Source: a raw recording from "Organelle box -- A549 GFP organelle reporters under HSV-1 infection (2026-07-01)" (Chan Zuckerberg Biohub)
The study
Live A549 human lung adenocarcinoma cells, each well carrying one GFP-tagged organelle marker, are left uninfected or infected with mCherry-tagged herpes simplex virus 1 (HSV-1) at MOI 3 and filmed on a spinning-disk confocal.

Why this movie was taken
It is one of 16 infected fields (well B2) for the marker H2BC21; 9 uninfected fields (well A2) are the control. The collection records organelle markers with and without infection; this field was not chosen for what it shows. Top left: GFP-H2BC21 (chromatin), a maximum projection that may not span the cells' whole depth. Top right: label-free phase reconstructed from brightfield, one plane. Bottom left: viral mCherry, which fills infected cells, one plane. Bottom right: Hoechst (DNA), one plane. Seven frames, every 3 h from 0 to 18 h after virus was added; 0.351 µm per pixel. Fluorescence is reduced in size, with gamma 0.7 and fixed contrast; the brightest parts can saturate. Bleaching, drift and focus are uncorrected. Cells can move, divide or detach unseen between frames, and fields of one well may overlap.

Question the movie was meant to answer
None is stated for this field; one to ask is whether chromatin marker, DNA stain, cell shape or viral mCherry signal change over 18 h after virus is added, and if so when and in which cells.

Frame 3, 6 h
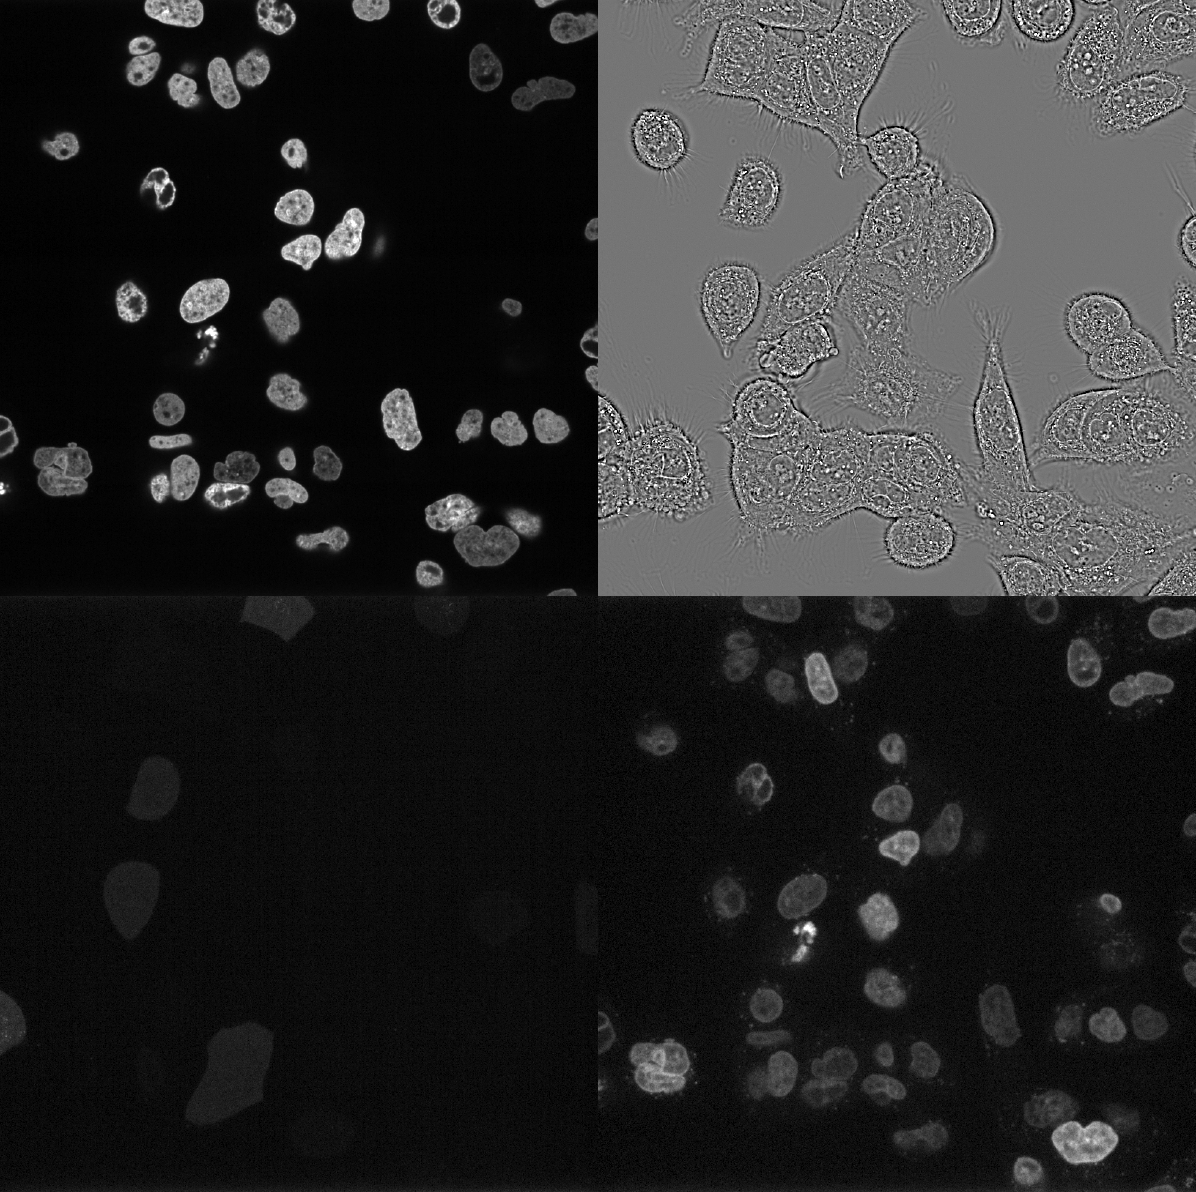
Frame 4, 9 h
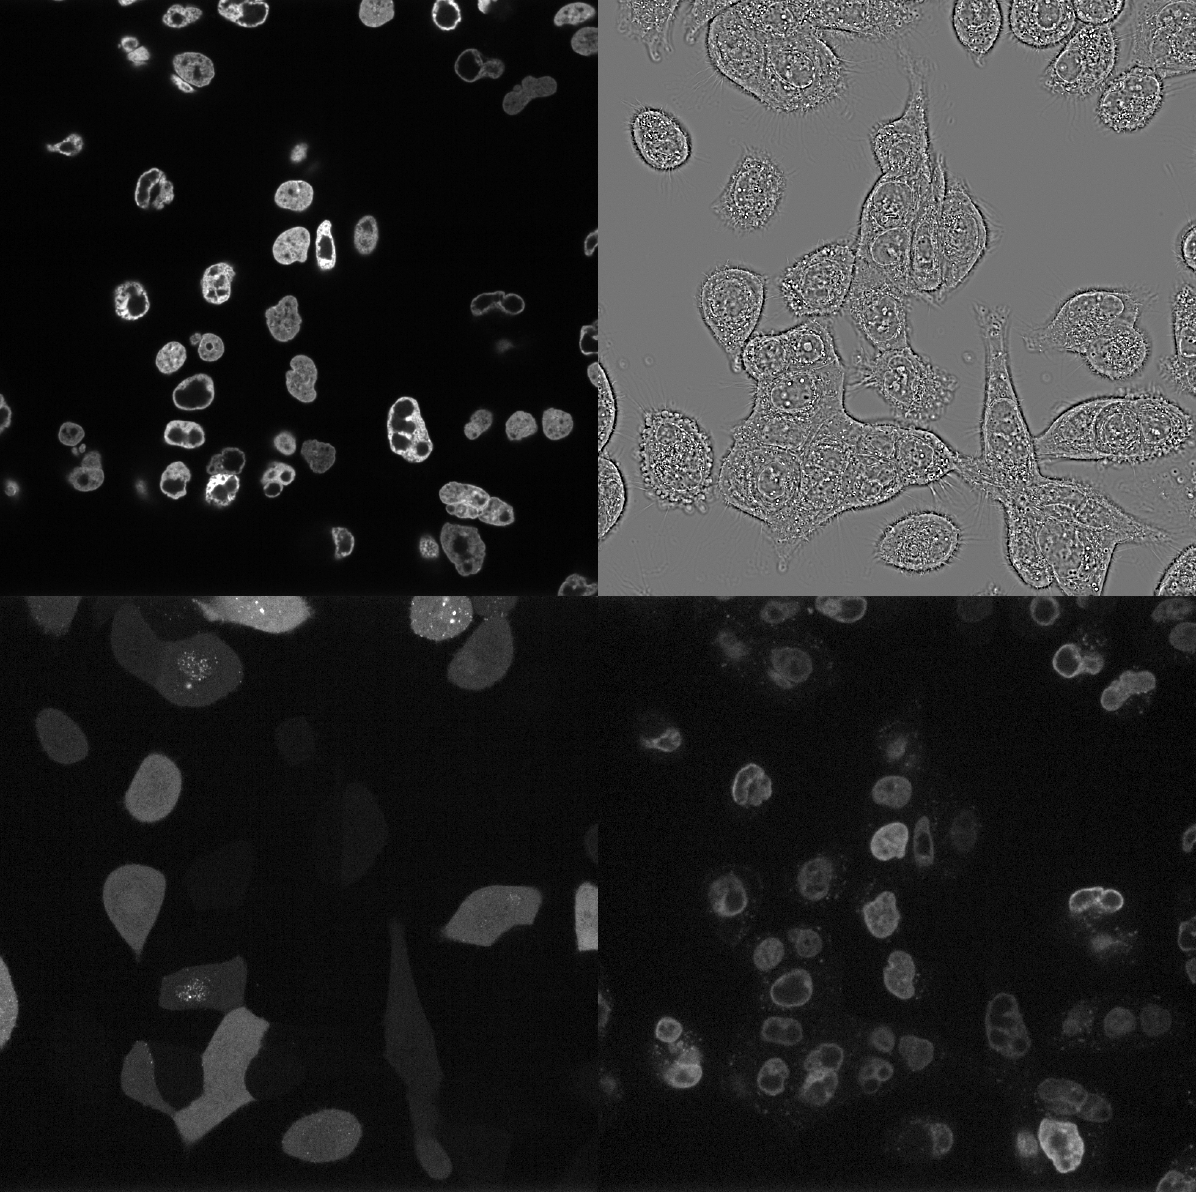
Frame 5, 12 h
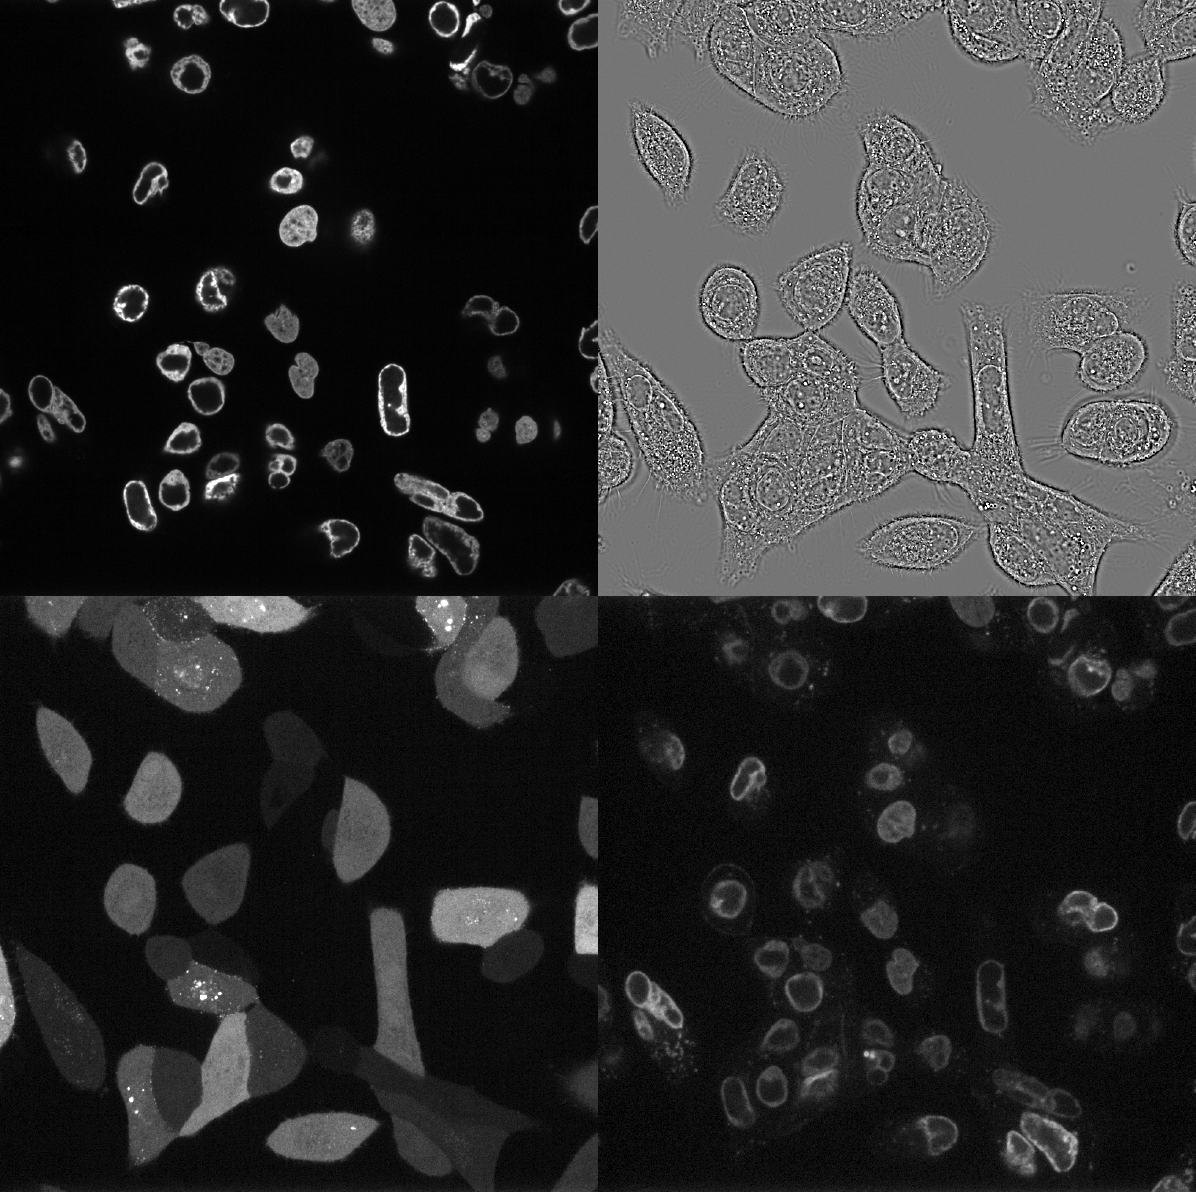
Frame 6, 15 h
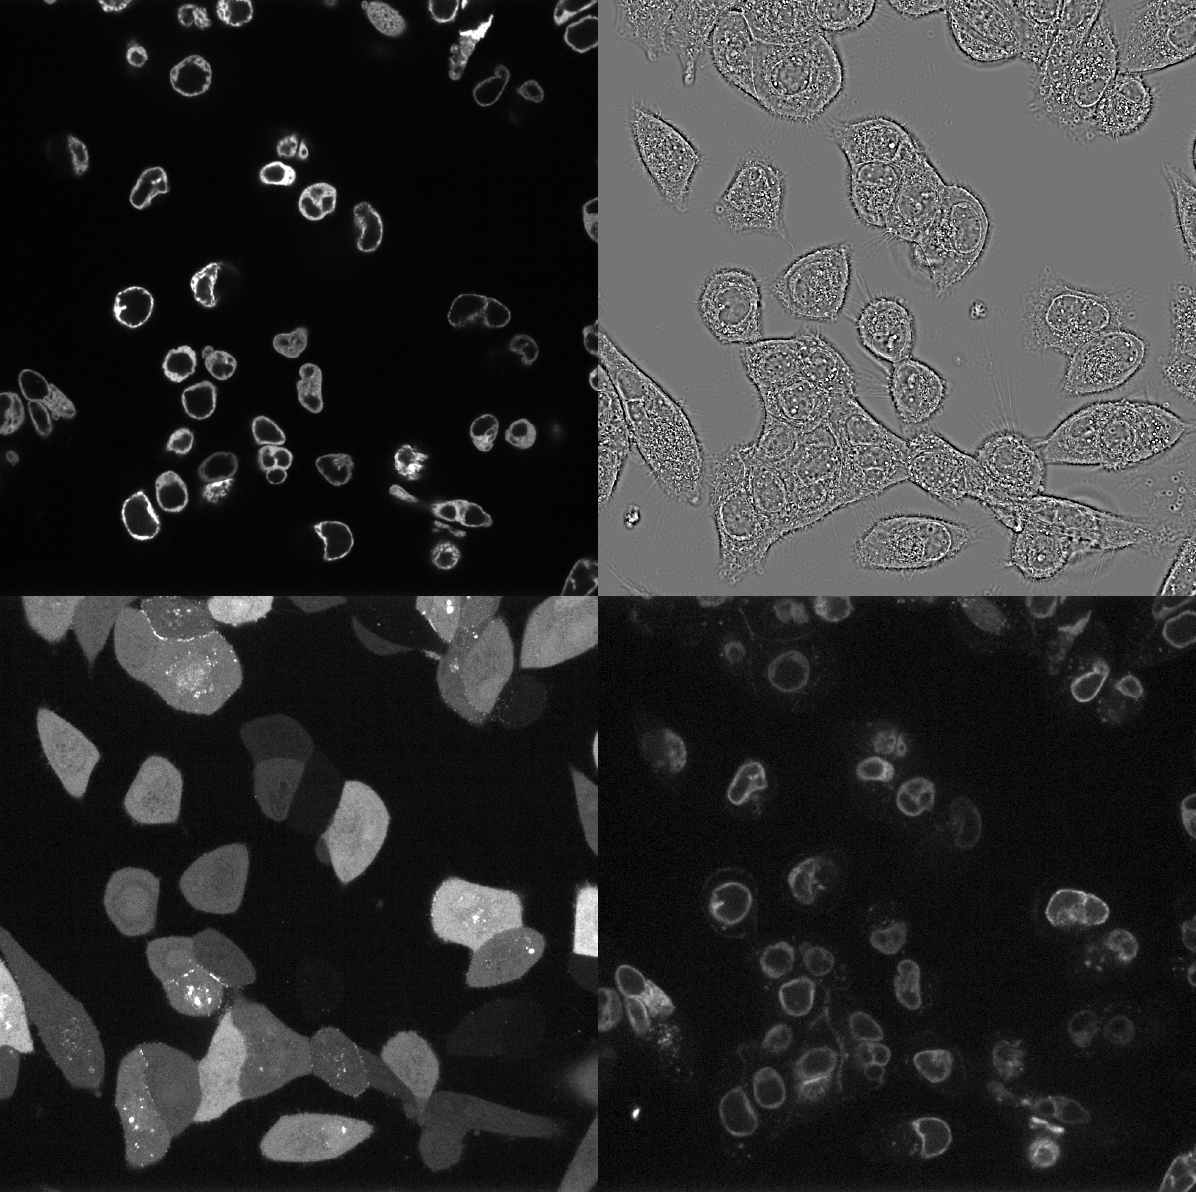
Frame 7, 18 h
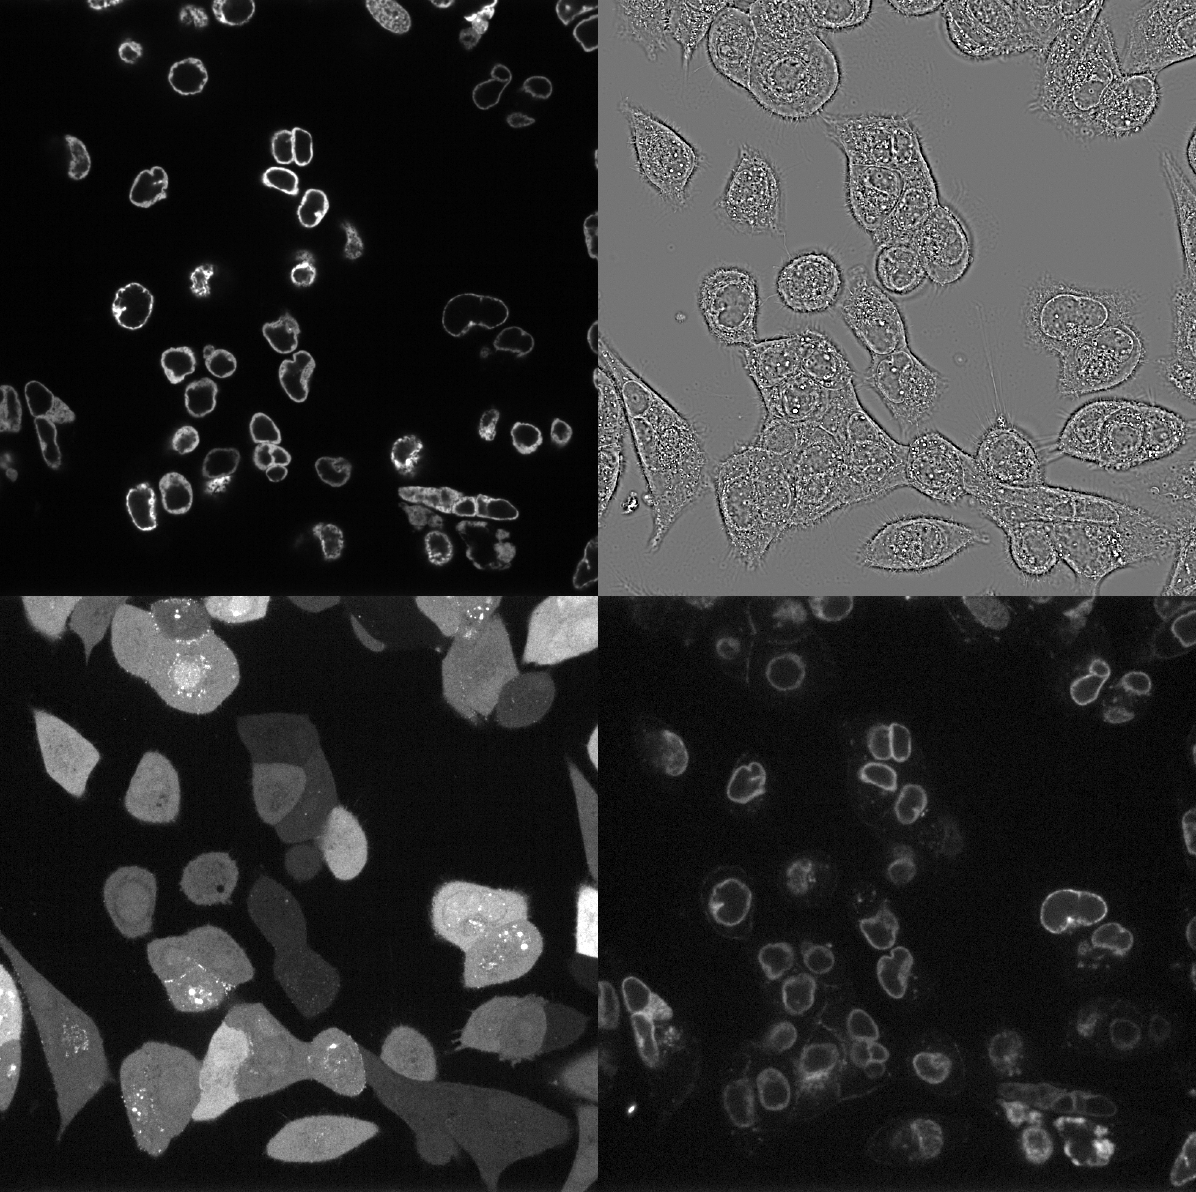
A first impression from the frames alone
Host chromatin hollows before the viral reporter becomes strong. Seen: H2BC21 and Hoechst leave round voids while mCherry in the same cells is faint or near background; mCherry rises one interval later (column cell 9 to 12 h, late neighbours 15 to 18 h). Known: replication compartments displace host chromatin, and fluorescent proteins need time to mature. Inference: either the reporter lags through its promoter or maturation, or some nuclei remodel while viral expression is weak. The order repeats in several cells, so mCherry level is a poor clock for nuclear infection stage.

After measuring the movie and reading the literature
Nuclear hollowing and weak viral glow appear together
In herpes-infected cells the DNA is pushed aside into a hollow ring while the virus's red marker is still weak, but sensitive measurement finds some red already there in 89 of 96 tracked nuclei, so hollowing is seldom seen to come first.

What these movies cannot test comes first: the order within a 3 h step, the reporter's promoter and maturation, and whether the voids are replication compartments.

HSV-1 is known to push host chromatin to the nuclear edge. The first reader saw hollow nuclei in cells whose mCherry was faint, brightening one frame later, and concluded that hollowing precedes strong reporter and that mCherry is a poor clock.

The cells are real. The column cell at 9 h has voids over 44% of its nuclear core (39% in Hoechst) and mCherry of 8 units, rising to 56 at 12 h. Two late neighbours and an upper-middle nucleus repeat this, 4 of 4. But none is at background when hollow: uninfected nuclei never exceed 0.61, and with gain the column cell is visibly red. Both signs appear in the same step.

I tracked nuclei in four infected fields of one well. At a mCherry cut of 2.5, which haze from bright neighbours almost never reaches, voids came first in 7 of 96 nuclei, both in the same interval in 62, and mCherry first in 27. At 5 the order is already reversed (25 void first, 18 mCherry first), and at 20 it is 47 against 8 of 90. Hoechst voids flip in the same way, and so do short-step tracks. So the reported order is right for a visibly bright reporter and is mainly set by the cut. Nor does mCherry-first follow: 20 of 32 such nuclei already had a small sub-threshold chromatin change, and a loose Hoechst cut gives 18 against 16 the other way.

Handling matters. The GFP projection hides voids, single-plane mCherry can miss a cell, and the display makes faint red look absent. Uninfected nuclei pass the void test in 2.5% of nucleus-frames and do not hollow.

The poor-clock claim is partly right. mCherry at first void spans 2 to 79. It tracks void area at 9 h (0.52-0.73 within fields) but hardly at 18 h (0.05-0.32). Weak cells nearly all brighten, with voids (48 of 49) or without (35 of 35). A reporter accumulating while compartments grow explains this; that mechanism is inferred.

Two nuclei of 95 had voids with no detectable mCherry and stayed faint, too few for a claim.

The record has no paper. Published live imaging shows chromatin displacement concurrent with compartment growth (PMC6832731) and reporter onset differing by more than 3 h between cells (PMC5671993). Only the per-nucleus tally is left as new, and it is what those papers lead one to expect.

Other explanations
1. A minority of nuclei remodel before detectable reporter. For: two convincing nuclei, main track 38 and field_B_2_12 track 14, of 95 at cut 1.5. Against: so few, with 3 h frames and one mCherry plane. Probably real but rare, about 35%; cause untested (few genomes, late arrival, weak or defective reporter).

2. The reporter truly starts after hollowing as a rule (late promoter). Against: at cut 2.5 mCherry first 27 v void first 7. Not excluded for the 62 ties, and maturation could delay visible signal. About 10%.

3. mCherry truly starts before hollowing as a rule. For: 32 v 4 at cut 1.5. Against: sensitivity of the two measures is not matched; 20 of the 32 mCherry-first nuclei already had a small sub-threshold change (GFP or Hoechst void of at least 0.05) at mCherry onset and only 12 had none. Not proved.

4. Artefact (tracking swaps, haze, drift, focus, bleaching, nucleoli). Haze and tracking were tested and do not remove the result at cut 2.5. Uninfected nuclei pass the void test in 2.5% of nucleus-frames. Rejected for the main pattern, but could account for individual cases.

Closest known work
Nearest, PMC6832731 (opened): live Hoechst or H2B-ECFP with EYFP-ICP4 HSV-1 at 5-10 min frames; compartment enlargement and chromatin displacement are concurrent, after 4 h in Vero and 7.5 h in B cells. Same hollowing. Different: the reporter marks the compartments and is an immediate-early protein; other cells; no order against a cell-filling reporter.

PMC5671993 (opened): live mCherry-NLS HSV-1 (CMV promoter, MOI 5) with Hoechst; red onset varies by more than 3 h between cells; compartment size measured by FISH in fixed cells. No per-cell order of voids and reporter in the passages read.

PMC7948757 (opened): ICP0/gC timestamp virus; infection stage varies widely between cells at any hour, so stage is read from early and late reporters. Cites chromatin displacement as known.

PMC10901367 (opened): early-to-late reporter delays vary widely between single cells.

Abstracts only: PMC5161387 (expression varies with number of initiating genomes), PMC5378911 and PMC5473834 (chromatin marginalisation).

Left as new: only the per-nucleus tally of void onset against a cell-filling reporter in A549, and two reporter-poor hollow nuclei.

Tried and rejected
- mCherry without local background: control maximum 5.4, too coarse. Replaced by 0-3 h background (control maximum 0.61).
- A single brightness cut as evidence of order: rejected, because the order flips.
- Cut 1.5 as the headline: replaced by 2.5 after the haze test.
- Could the data handling produce the result? The GFP maximum projection can fill in voids and so favours mCherry first; single-plane Hoechst gives a similar tally (8/58/30 at 2.5). mCherry and Hoechst are single planes, so an out-of-plane cell can look dim and favour void first. Gamma and fixed contrast make faint mCherry look absent by eye, which favours void first; gamma was undone. Three-hour frames cause the ties.
- Stricter void cut (0.25): 2/52/40 at 2.5; looser (0.08): 12/57/23.
- 26 nuclei without voids at 18 h (all mCherry-positive): not pursued; some may be out of focus or dead.
- Not run: the other 12 infected fields (not available or not opened), ICP4 or ICP8 marker, polymerase inhibitor, faster frames.

